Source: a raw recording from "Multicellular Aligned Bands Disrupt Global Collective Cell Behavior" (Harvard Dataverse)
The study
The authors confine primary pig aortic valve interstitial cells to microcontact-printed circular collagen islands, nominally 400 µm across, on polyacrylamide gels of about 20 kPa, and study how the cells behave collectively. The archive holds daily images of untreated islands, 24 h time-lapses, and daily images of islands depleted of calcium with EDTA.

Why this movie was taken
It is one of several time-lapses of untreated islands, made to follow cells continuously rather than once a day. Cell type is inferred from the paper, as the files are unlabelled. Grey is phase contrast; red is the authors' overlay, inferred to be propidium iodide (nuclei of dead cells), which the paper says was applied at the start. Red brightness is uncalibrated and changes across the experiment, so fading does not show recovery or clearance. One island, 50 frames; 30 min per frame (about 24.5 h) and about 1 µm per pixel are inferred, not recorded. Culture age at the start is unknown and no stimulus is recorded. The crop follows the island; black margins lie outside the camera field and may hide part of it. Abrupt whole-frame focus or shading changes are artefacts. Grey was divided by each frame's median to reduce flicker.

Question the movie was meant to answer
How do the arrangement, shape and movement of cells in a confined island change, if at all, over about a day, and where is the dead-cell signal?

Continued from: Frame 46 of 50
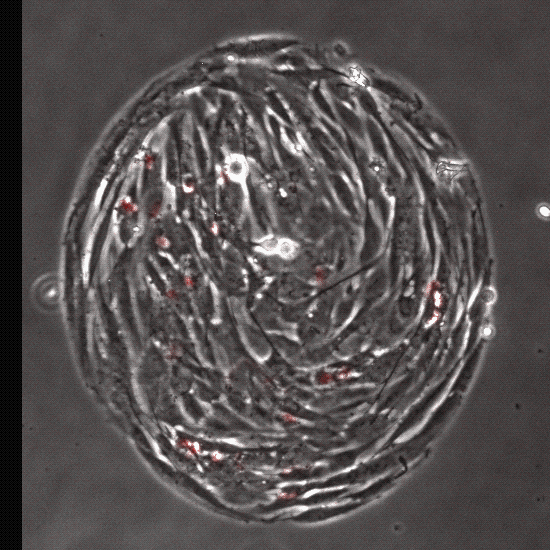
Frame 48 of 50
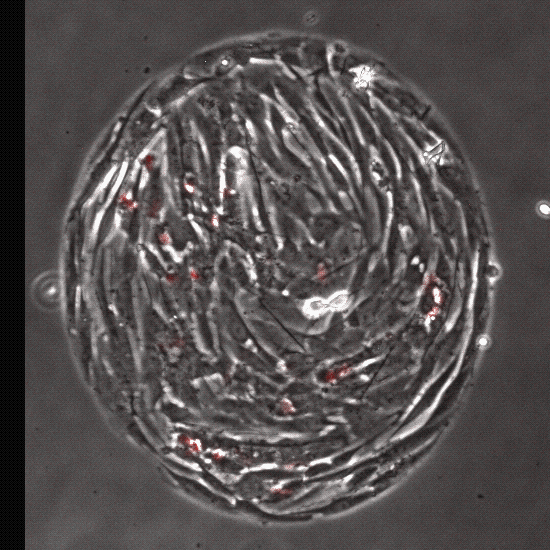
Divisions around the core are completing quickly, but the daughters follow conflicting local directions. The upper-left tailed sphere becomes two touching bodies stacked along its old track within 30 min, then flattens into steep, parallel processes under a bright arch, confirming the mitosis I suspected. The two-lobed body at the core flattens in the first half hour, supporting cytokinesis, though I cannot follow its daughters. Below the central labelled nucleus, bright contracted bodies gather and then resolve into a dumbbell with a narrow waist, most simply another cytokinesis. Its axis lies along the lower arcs, across the ends of the steep streams. Proliferation here is therefore adding cells to both sides of the orientation conflict without removing it.

The larger right-rim body slides about 25 µm upward while the top clump and central labelled nucleus barely move. The sheet continues its slow anticlockwise turn, about 1° in the hour, with unequal local speeds rather than as a rigid block. Unlabelled bright bodies reappear beside the right-hand cluster, weakening my vacuole reading. Rim order holds, and no new deaths are clear.

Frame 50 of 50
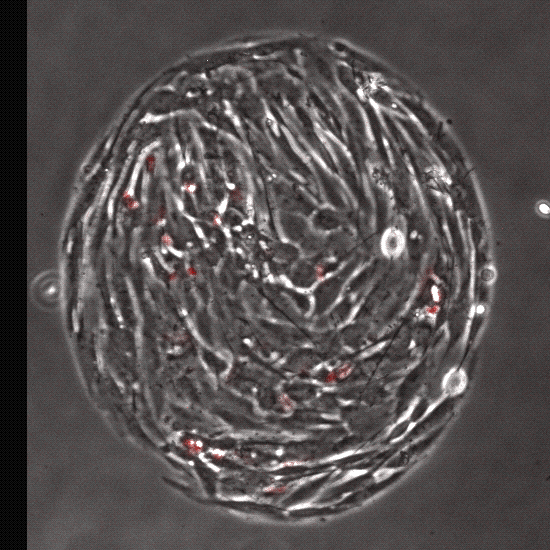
The island ends the day still proliferating, with its central conflict unresolved. Edge order is intact along the sides and bottom, but it has weakened under the top edge, where steep spindles now reach close to the rim. The dumbbell below the central labelled nucleus flattens within 30 min into slender cells along the lower arcs, supporting cytokinesis. In the last half hour an unlabelled oval appears right of the core, probably a neighbouring spindle entering mitosis. A tailed sphere appears among the lower-right rim spindles, then shifts about 25 µm outward and stays round, so division is likely but unproven.

Left of the core, the steep parallel processes give way to a lacy mesh of bright strands around dark, rounded areas, and similar areas lie in the flat patch. Cells there may be retracting and opening gaps, or these may be thin, spread cells. A bright forked border now lies where the streams meet.

The small body at the right edge slides about 30 µm upward, in the same sense as the sheet's continuing turn of nearly 1° in the hour, while most labelled nuclei barely move, so the turn is slow and not rigid. The dead-cell signal keeps broadly its starting distribution, with no clear new deaths.

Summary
Aortic valve interstitial cells in this island form a crowded sheet ordered by its edge. Rim cells run circumferentially, probably because cells cannot spread off the collagen and neighbours share alignment through crowding and contact. This marginal order lasted almost the whole 24.5 h, apart from a brief bulge at the top near 21 h and some loosening there at the end. Farther in, concentric order eroded: on a scale where 1 is perfectly concentric and 0 has no preference, the rim stayed near 0.9 to 22.5 h, while the belt about halfway to the centre fell from about 0.7 to 0.35. Meanwhile cells kept rounding, and several formed touching pairs that flattened within about 30 min, strongly favouring division. Clear examples came at 6.5–7 h near the centre, 11–12 h at the rim and 22.5–24.5 h around the core. Many daughters followed the local cell direction.

The interior never settled. Crossing central cells became streams around a sparse core by 11.5 h. Spindles entered it at 14.5 h, a flat patch opened by 17.5 h, and cells refilled it from 21 h. Streams still met at an angle at the end. Left-interior cells slid past one another, carrying dead nuclei. In the first half these motions showed no clear net turn; from about 12 h the sheet also turned slowly anticlockwise, about 10° in 12 h.

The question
Partly answered. Spindle-shaped cells kept circumferential rim order while the interior lost it (frames 1, 25, 36, 50). Shape changes were mainly transient rounding and respreading (15, 24–25, 46–50). Movement was mostly local shear (8, 18, 30), with the slow, non-rigid turn added in the second half (26–50). Loose bodies on the rim slid either way and do not report it. Propidium iodide marked mainly the left half, lower band and right-rim cluster, with one nucleus near the centre and little at upper right; the pattern was broadly similar at the end. Signal faded out by frame 21 and was undetectable through frame 25, and later dye availability is unknown, so new deaths cannot be excluded. Distances are approximate: at the inferred scale the island is about 450 µm across, above its nominal 400 µm, so they may be overestimated. One island cannot establish what is typical.

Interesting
1. The core may be a topological defect that division does not remove. Cells aligned with the edge of a disc must leave orientation defects inside (PMC8767198). Streams met at sharp angles from 11.5 h, and divisions on both sides left the conflict in place while concentric order around it fell. Confidence is moderate. Orientation maps across many islands, with and without division blocked, would test this.

2. Dead nuclei stayed in the sheet and were carried back and forth, one about 60 µm toward the top between 7 and 8.5 h as a newly divided pair respread beside it. Retention is fairly clear; the cause is not. Corpses could be trapped between cells or engulfed but poorly degraded. Confocal imaging with membrane and lysosome markers would distinguish these.

3. A slow collective turn emerged from shear. The estimate is 10° anticlockwise, with an uncertainty of about 6–14°, reaching roughly 3 µm/h at the rim. In 3T6 fibroblasts around ridge-patterned +1 defects, cells instead moved clockwise and anticlockwise in roughly equal numbers (PMC10372565). The turn is fairly clear in this island; its cause is unknown, and crowding or an intrinsic cell bias are guesses. Tracking labelled nuclei of living cells across many islands, with division or myosin inhibited, would show whether its sense is fixed and what drives it.

